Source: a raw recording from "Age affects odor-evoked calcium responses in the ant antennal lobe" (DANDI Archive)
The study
The authors image calcium in the antennal lobe of living clonal raider ants (Ooceraea biroi) during odour stimulation, to ask whether odour coding differs between young, nurse-like ants (about two weeks old) and older, forager-like ants (about two months old). Stimuli are five general odorants, two alarm pheromones (each at 3% or 48% in paraffin oil) or the solvent.

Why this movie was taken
It is one of many ant-and-odour trials. An 18-day-old worker received 48% propionic acid, a general odorant, triggered from 2.4 to 7.4 s. GCaMP6s (brighter when calcium rises) is in Orco-positive olfactory sensory neurons, whose axons end in the glomeruli. Two-photon, right antennal lobe; up is lateral, right is anterior, though the picture may be rotated or mirrored. Top row: mean of 4 planes 25-70 µm deep; bottom row: 85-130 µm. Left: fluorescence, contrast set separately for each row. Right: change from the mean of the first 3 volumes (dark grey none, brighter a rise, black a fall). 40 volumes, 1.21 s apart, 0 to 47.18 s; 0.385 µm per pixel. Only 8 of 33 planes are used, aligned in x and y only; depth shifts can cause flicker or mottling, and bleaching slow dimming.

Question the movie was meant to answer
Does calcium in the glomeruli change around the odour, where, when and for how long, and can it be told apart from movement or bleaching?

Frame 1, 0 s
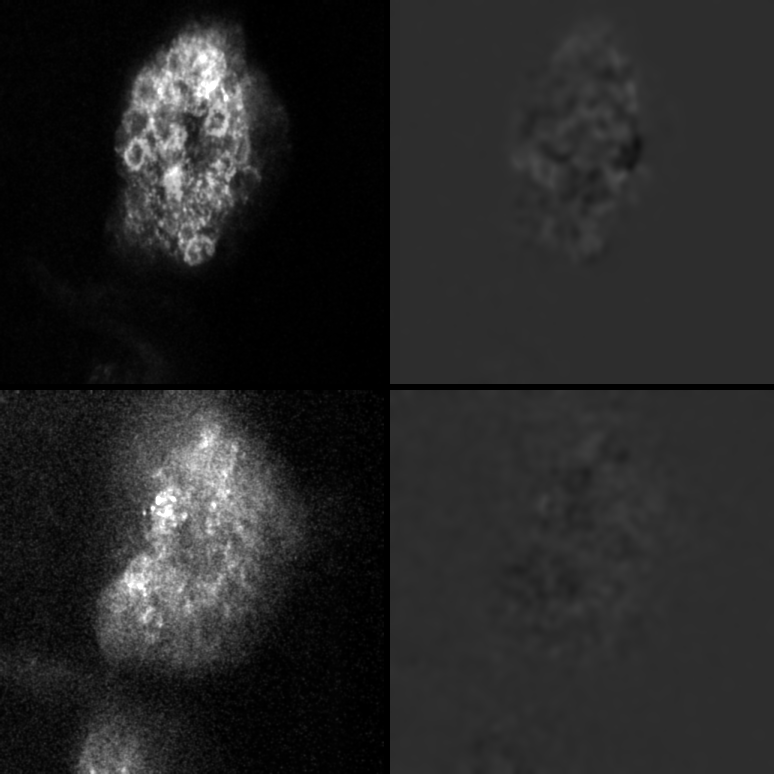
The antennal lobe is the ant's first olfactory relay. Sensory neurons in the antenna send their axons here, and in insects generally, neurons sharing a receptor converge on the same glomerulus. Odorants open channels formed by a tuned receptor and Orco; the resulting spikes let calcium into the axon terminals, driving transmitter release onto projection and local neurons. GCaMP6s therefore reports sensory input, not lobe output. The test is whether propionic acid recruits a few glomeruli or many. In other insects, short-chain acids are often detected by ionotropic receptors that do not need Orco (in flies, Ir75a with Ir8a; PMC8575457), so some of the response could lie in unlabelled neurons.

Before odour, the terminals are at rest, and their basal GCaMP signal maps the input. In the shallower planes, labelled axons outline closely packed glomeruli as rings with dim cores, consistent with terminals ending in an outer rind, as in honeybees (PMC4148592), around cores probably filled by unlabelled dendrites. Deeper glomeruli are blurred by scatter, though two clusters of bright terminals stand out, one posterior and one posterior-medial. The change maps are nearly flat, as expected for a volume that belongs to its own baseline; the small dip at the shallow anterior edge precedes the odour and probably reflects slight movement.

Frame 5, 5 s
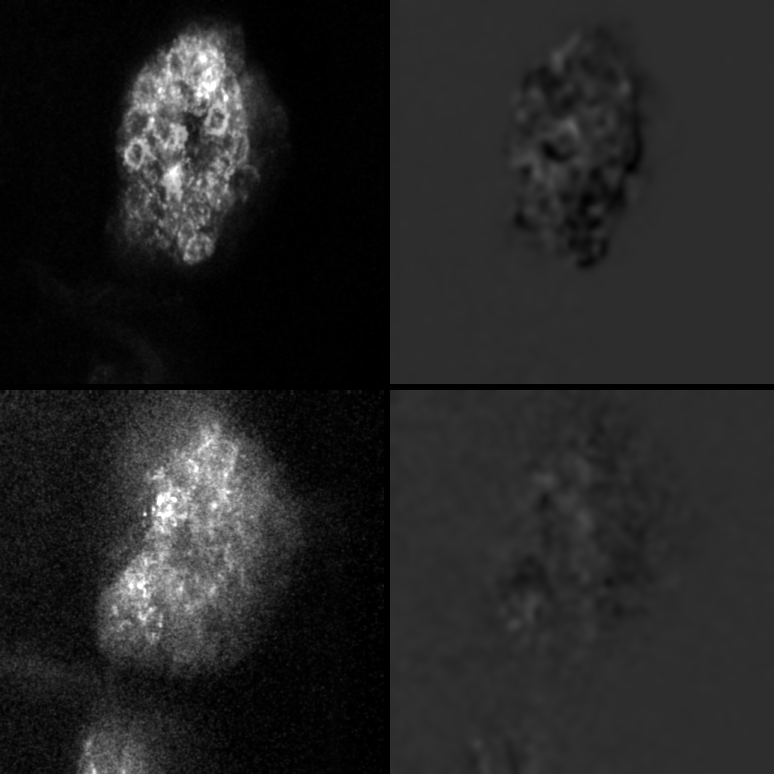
Propionic acid has been on for about 2.5 s, yet no glomerulus shows a clear calcium rise across its terminals. The lobe was already moving before the odour: at 1 s the anterior edge brightens, another ring shows briefly in the medial-anterior region, and the outlines largely return by 2 s. In the shallower planes, the strongest increase is a crescent on one side of a central glomerulus with a loss on the other. The same crescent was reversed at 1 s, before any odour, and calcium entering the whole terminal rind should brighten the full ring, so this glomerulus has probably shifted again.

Terminals toward the medial and anterior edges dim at 4-5 s. Receptor inhibition or GABAergic presynaptic inhibition could lower resting calcium, but the ring-shaped glomerulus at the medial pole also loses its crisp outline, so tissue moving in depth is the simpler explanation. The fall is too abrupt and patchy for bleaching alone.

Two faint rises are possible responses. A deeper posterior-medial cluster gains less than a tenth at 4 and 5 s, but is speckled and borders a fall. A spot at the shallow posterior-lateral edge grows from about 10% to 19% above rest. Movement could produce both; so far, any Orco-dependent input looks weak or sparse.

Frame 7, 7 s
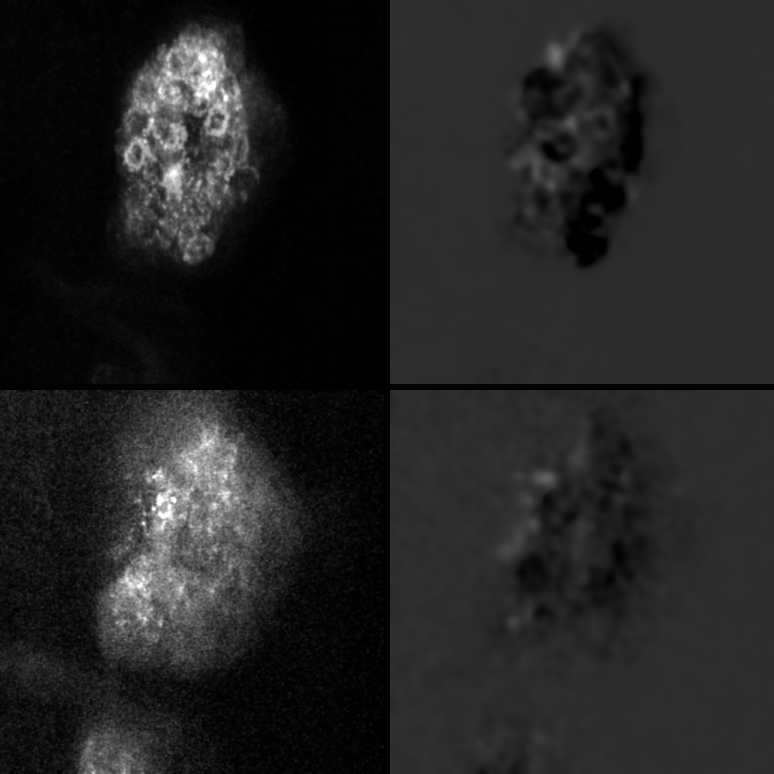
The antennal lobe loses signal while propionic acid is still arriving, and this looks more like movement than odour coding. The shallower planes fall steadily from about 5% to 11% below rest between 5 and 7 s. Terminals along the anterior and medial-anterior margin lose most, while in the deeper planes a thin strip along the posterior edge brightens beside darkening tissue. Receptor-driven calcium entry should follow glomerular borders, so this opposed pattern fits a tilt or local deformation that brings new depths into view. Muscle or gut movement could cause this, perhaps as a reaction to such a pungent acid, but that is a guess.

The posterior-lateral edge spot is now the strongest rise, about 44% above rest at 7 s, and its climb during the odour is what a response would look like. However, it is a small patch on the lobe's margin rather than a whole rim, it lies on the same posterior side as the gaining deep strip, and its signal already varied before the odour.

The deeper posterior-medial candidate shrinks to a small spot amid falling signal, although sustained input would probably keep GCaMP6s bright. One shallow central-anterior glomerulus keeps its rim near baseline while its core darkens, so its ring in the change map is not a calcium rise. Presynaptic inhibition cannot be excluded beneath the movement.

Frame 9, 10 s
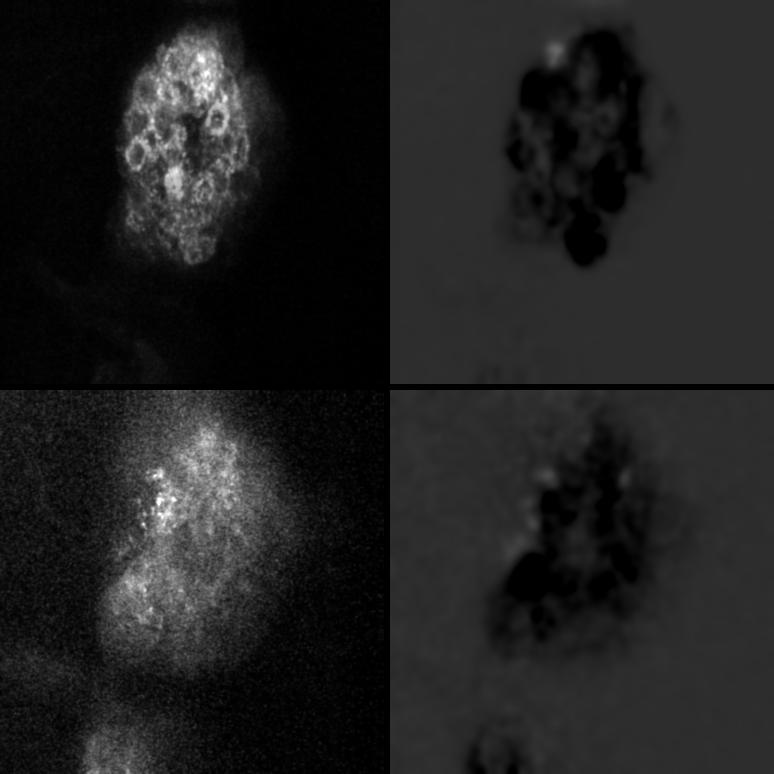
Propionic acid stops at 7.4 s, and the sensory terminals lose GCaMP6s signal across most of the lobe by 10 s. The largest single drop comes between 8 and 10 s, from about 15% to 21% below rest in the shallower planes and from 14% to 24% in the deeper ones. A lower resting calcium, through GABAergic presynaptic inhibition or reduced receptor-neuron firing, could produce such a broad fall. However, the glomeruli also change form: one central ring breaks up while another emerges in the dimming medial-anterior region, so different tissue is entering the imaged planes. The separate structure medial to the lobe also darkens in the same step, which inhibition within the lobe would not explain. Movement in depth probably dominates, perhaps masking real inhibition.

The deeper posterior-medial candidate is now about a quarter below rest. The central-anterior glomerulus keeps its bright ring but slips slightly below baseline with the general loss; it had not risen, so this is not odour-offset decay. The posterior-lateral spot falls from its peak but outlasts the odour and divides in two as a small separate profile becomes distinct on the lobe's margin. That fits new tissue coming into focus better than a decaying response.

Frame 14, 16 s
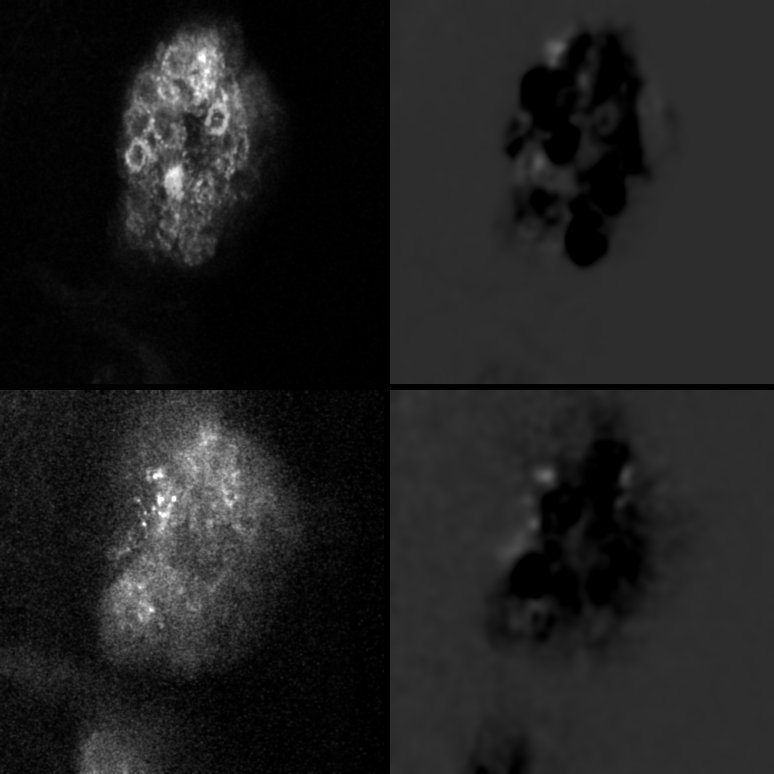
The antennal lobe is still changing depth rather than recovering from the odour. After a pause at 11 s, the shallower losses deepen smoothly, from about 20% to 26% below rest by 16 s, and the deeper ones deepen mainly between 12 and 14 s. The ring at the medial pole falls from about 41% to 55% below its starting level. This comes several seconds after propionic acid ended, too late for odour offset, and no simple bleaching would spare some glomeruli so completely. Lasting presynaptic inhibition could keep calcium low, but it should dim rings without dissolving them, and here several central and medial rings blur into diffuse terminals while two others stay crisp. In the deeper planes, terminal clusters along the posterior edge and at the posterior-medial pole break into sharper points as the tissue around them darkens, again suggesting a different depth.

A small rise beside the sharp posterior ring covers only part of a glomerulus. It was already present during the odour, vanished at 10 s and has returned since 12 s, so it follows the tissue's position rather than the stimulus. The central-anterior ring holds about a tenth below its starting level, while its neighbours fall far further.

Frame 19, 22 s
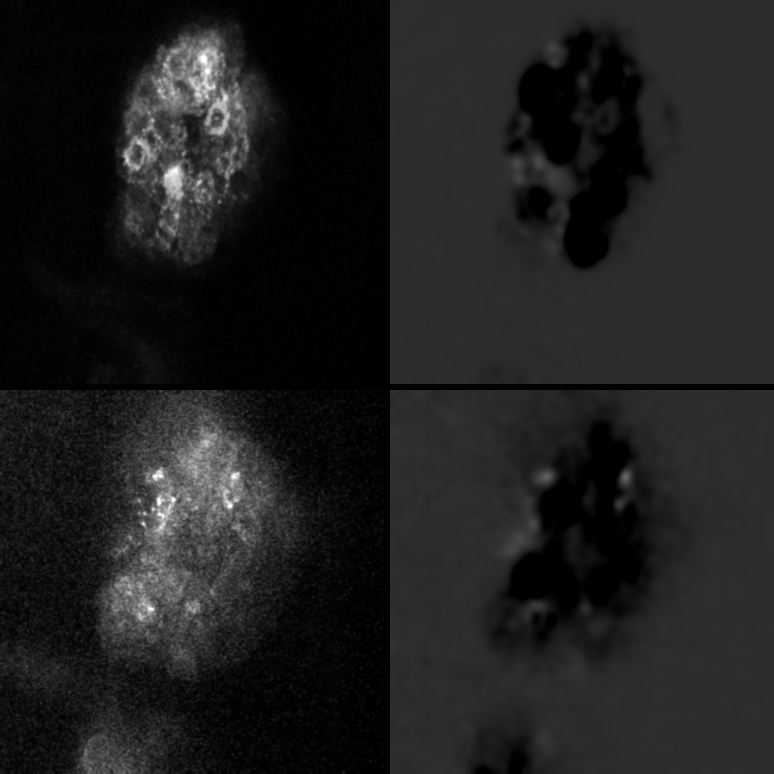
The antennal lobe has not recovered 15 s after propionic acid ended; it seems to be creeping further in depth. In the shallower planes, the loss spreads slowly and patches along the medial-anterior side merge, while the sharp posterior ring softens slightly. In the deeper planes, a punctate terminal cluster near the anterior edge brightens abruptly between 16 and 17 s, to about 50% above rest, and then stays bright. A small spot and a rounded outline near the medial pole emerge by 22 s, as tissue around them stays dark.

Late receptor firing could brighten selected terminals, but these gains begin unevenly long after the odour and do not decay, and the structure medial to the lobe also shows a crisper edge by 22 s. Shared refocusing explains this better than calcium entry. Bleaching may add to the slow dimming, but cannot create new outlines. The central-anterior ring remains about a tenth below baseline, so no odour-locked response can be separated from the movement.

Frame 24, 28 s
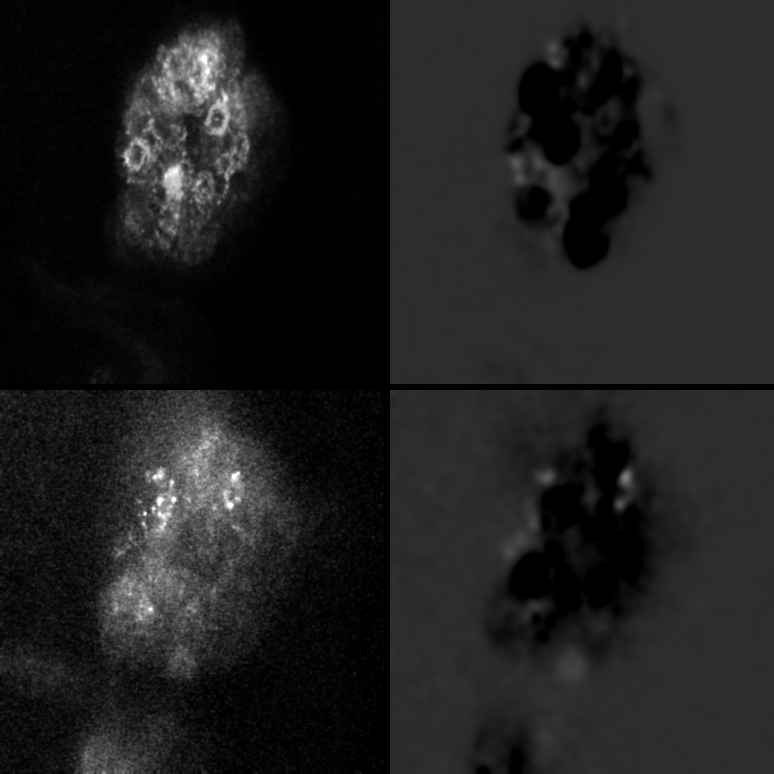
The antennal lobe is now nearly stationary, with only slow residual drift, and its sensory terminals show no new response 20 s after propionic acid ended. In the shallower planes, the sharp posterior and central-anterior rings hold their form and brightness. Near the lateral pole, the small ring loses its outline while the surrounding loss lightens slightly, which suggests that different terminals are entering focus rather than calcium recovering.

In the deeper planes, the rounded structure at the medial pole rises clearly, from its starting level at 22 s to about 45% above it by 28 s; the change map shows less because it damps dim tissue. Its whole-profile gain is glomerulus-like, so calcium is harder to exclude here than in the earlier crescents. However, the rise began more than 10 s after the odour and builds over several seconds, so slow refocusing remains likelier. The small spot beside it flickers and is fainter now, and the edge of the structure medial to the lobe has softened again; neither marks lasting terminal activity.

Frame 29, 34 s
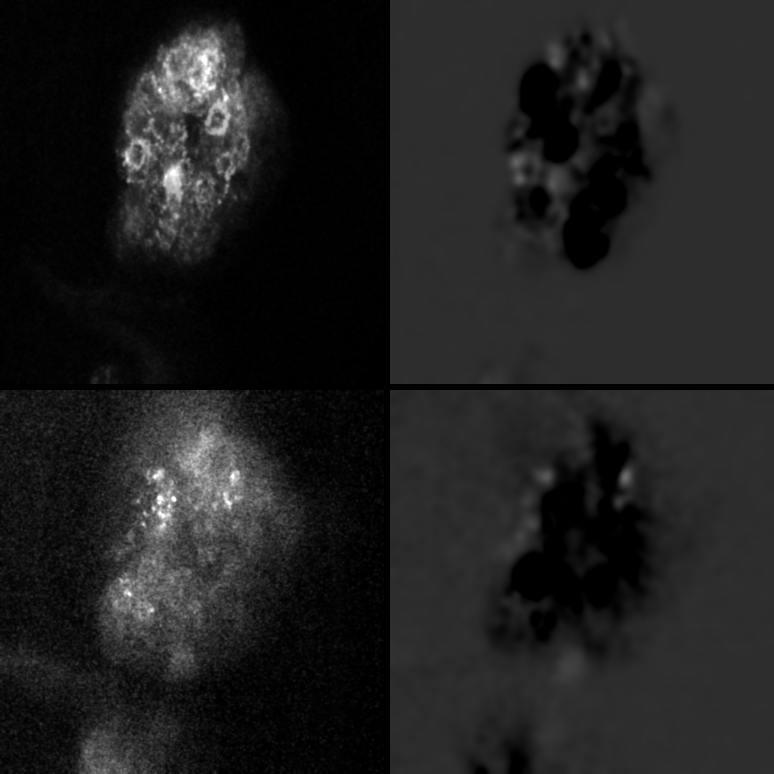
The antennal lobe starts to move in depth again, and its sensory terminals show no response 27 s after propionic acid ended. The shallower lateral half begins to brighten at 30 s. Around 33 s, the deeper terminal clusters soften and a small glomerulus-like ring appears in the lobe's centre for a single volume, with only faint fragments before and after. A spontaneous burst could light one glomerulus, but it should not blur clusters elsewhere at the same moment, so the ring probably passed briefly through focus.

By 34 s the shallower losses have lightened laterally and toward the posterior-medial side, while the posterior and anterior rings alter their outlines. Terminals recovering from inhibition could brighten, but the structure medial to the lobe also brightens at 31-33 s and fades again by 34 s, favouring a shared shift.

The rounded medial structure stops rising and holds about half above its starting level, which gives no support to growing receptor input there.

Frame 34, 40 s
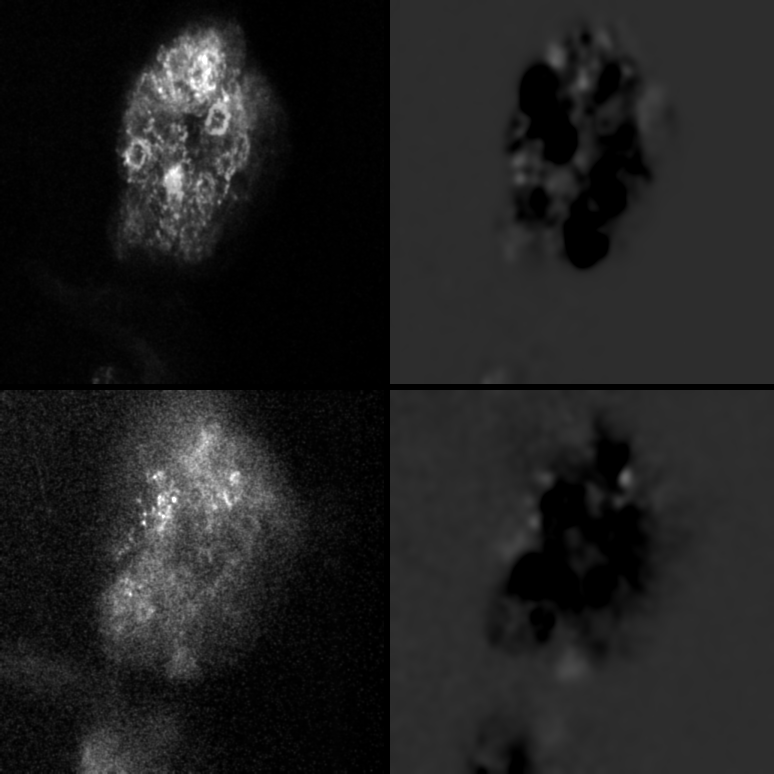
The antennal lobe is still drifting slightly, and its sensory terminals show no new odour-related calcium response more than 30 s after propionic acid ended. In the shallower planes, the posterior and central-anterior rings keep their places and form. The anterior-lateral loss shrinks a little by 40 s, and the lightening seen at 34 s has not reversed. Two lateral patches strengthen: the posterior-lateral edge spot climbs back to about 25-30% above rest and a nearby lateral spot to about 20-25%. The edge spot can therefore brighten by a similar amount without any odour, which weakens it further as a response.

In the deeper planes, the posterior and anterior terminal clusters persist, but individual points are exchanged. From 38 s the posterior-medial points soften, while faint fragments of a rim appear in the lobe's centre. Asynchronous firing could make single terminals flicker, but changes this scattered, without a whole glomerulus brightening, fit small depth movements better.

The rounded medial structure stays about half above its starting level and is slightly clearer by 40 s. A plateau this long is not the decay of a brief odour response, though spontaneous activity cannot be excluded.

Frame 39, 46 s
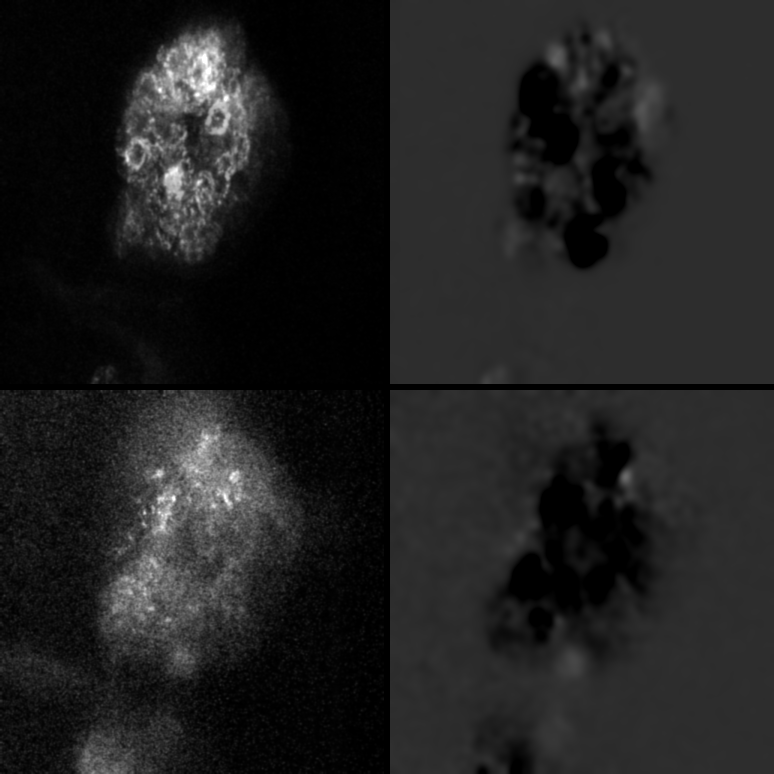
The antennal lobe is still moving slightly in depth, and its sensory terminals show no sustained odour-related calcium response nearly 40 s after propionic acid ended. In the deeper planes, a small ring in the lobe's centre begins to form at 44 s, is clear at 45 s and is gone by 46 s, in the same place as the one at 33 s. A repeated spontaneous burst could light the same terminals, but GCaMP6s would probably still glow one volume later, so this is more likely the same glomerulus passing through focus again.

As the ring comes and goes, the shallower anterior-lateral margin brightens and losses shrink, with the shallower planes recovering from about 23% to 19% below rest since 44 s. The region of the medial ring regains some signal without regaining its first outline, so the lobe has probably shifted partly back rather than terminals regaining calcium. The posterior and central-anterior rings persist, and the rounded medial structure holds its plateau.

Overall, this trial reveals no odour-locked response separable from movement. That does not show that the ant failed to detect the acid: weak Orco-dependent input could be masked, and ionotropic-receptor neurons are probably unlabelled.

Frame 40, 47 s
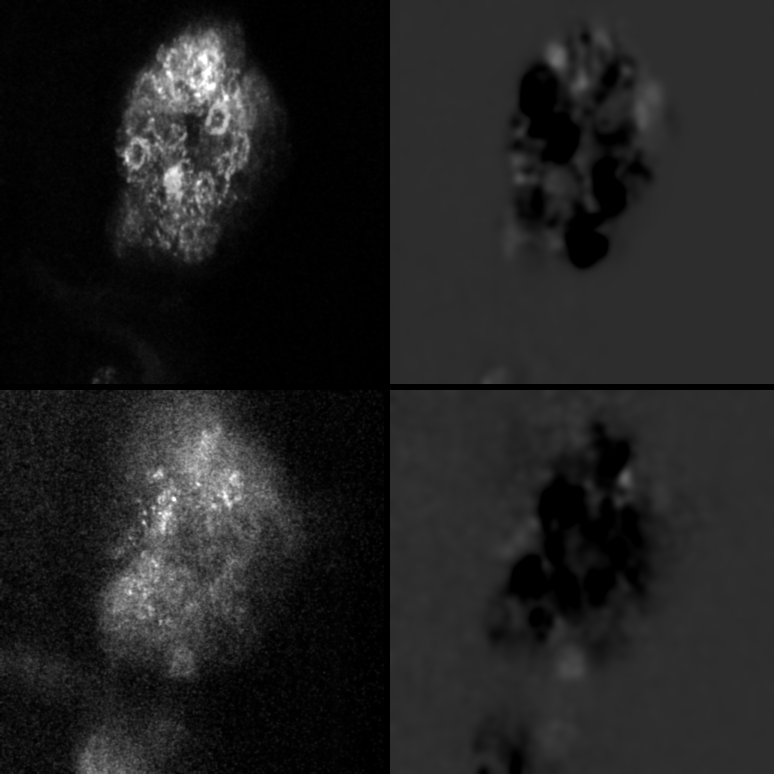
The antennal lobe ends the recording displaced from its starting depth, and its sensory terminals show no new calcium response in this last volume. The shallower posterior and central-anterior rings keep their form and brightness, and the losses keep nearly the same borders in both depth ranges. Because different terminals now fill much of the imaged volume, these losses cannot be read as lowered resting calcium.

In the deeper planes, single points in the posterior cluster sharpen slightly, and the rounded medial structure looks better outlined, with a more even interior, while its gain stays about the same. Calcium entering its terminals should mainly brighten it, so clearer edges without a clear further gain favour slow refocusing on a glomerulus-like structure. One volume is too little to be sure, and weak spontaneous activity remains possible. The final volume gives no reason to change my conclusion about propionic acid.

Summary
In the ant antennal lobe, Orco-positive sensory neurons end in glomeruli, where spikes admit calcium and trigger transmitter release. GCaMP6s here reports that input. At rest (0 s), many shallow glomeruli appear as labelled rims around dim cores, while deeper terminals form compact, punctate clusters.

Propionic acid arrived from 2.4 to 7.4 s, but no whole glomerulus showed a convincing rise and decay. The lobe had already moved at 1 s, before the odour. From 4-5 s, signal fell along the medial and anterior margins; the sharpest drop, between 8 and 10 s, spread it across most of the lobe. Glomeruli changed form as they dimmed: the crisp medial ring at 0 s had largely dissolved by 22 s, while other rings stayed sharp. The loss deepened gradually to about 30% below rest by 22 s, and the shallower planes eased back to about 18% below by 47 s. The same deeper ring appeared for about a volume at 33 and 45 s. A rounded medial structure passed its starting level at about 23 s and then held roughly half above it. The lobe probably moved in depth and ended displaced. Presynaptic inhibition could lie beneath this movement but cannot be separated from it.

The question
The movie answers partly. The signal clearly changes around the odour, mostly as widespread losses starting at 4-5 s, deepening after odour offset and only partly easing after 30 s. No odour-locked glomerular response can be separated from movement. The 0, 10 and 22 s frames show this best: rings dissolve while others persist, and the separate medial structure also darkens. Bleaching may contribute slowly, but cannot explain abrupt losses or new outlines. The most response-like rise is a spot at the shallow posterior-lateral edge, which climbs during the odour to about 44% above rest at 7 s. It then divides as new tissue comes into focus, climbs again after 38 s without odour, and shows only a small rise (below a tenth) at the matching place in another propionic-acid trial of this ant. The faint posterior-medial rise (4-5 s) is unconfirmed, and the central-anterior rim never rose. A weak response or inhibition could be hidden, so this trial does not show that the ant failed to detect propionic acid.

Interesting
1. The lasting dimming began during the odour. A pungent acid could evoke muscle or gut movement, but the early fall is not specific to it (low confidence). By 8.5 s the same ant had dimmed about 6-9% in both another propionic-acid trial and a 4-methyl-3-heptanone trial, against about 15% here; by 14.5 s the propionic-acid repeat had dimmed further (13-18%) than the alarm-pheromone trial (9-10%). Comparing onset times with solvent trials while filming the antennae and mouthparts, and tracking depth with all 33 planes, would test this.

2. A compact, solid bright profile near the shallow lobe's centre keeps its place and stays within about 7% of its starting brightness while nearby rings dissolve. It could be an axon bundle running along the depth axis, which would tolerate depth movement, or a densely filled glomerulus. The persistence is clear; its identity is a guess. Tracing it through a full stack, with a synaptic marker, would distinguish these.

3. Posterior deep terminals form separate bright points rather than rims. They could be large boutons of a distinct neuron class, or ordinary rims broken up by scatter (low to moderate confidence). High-resolution imaging of cleared brains with single-neuron labelling would show which.

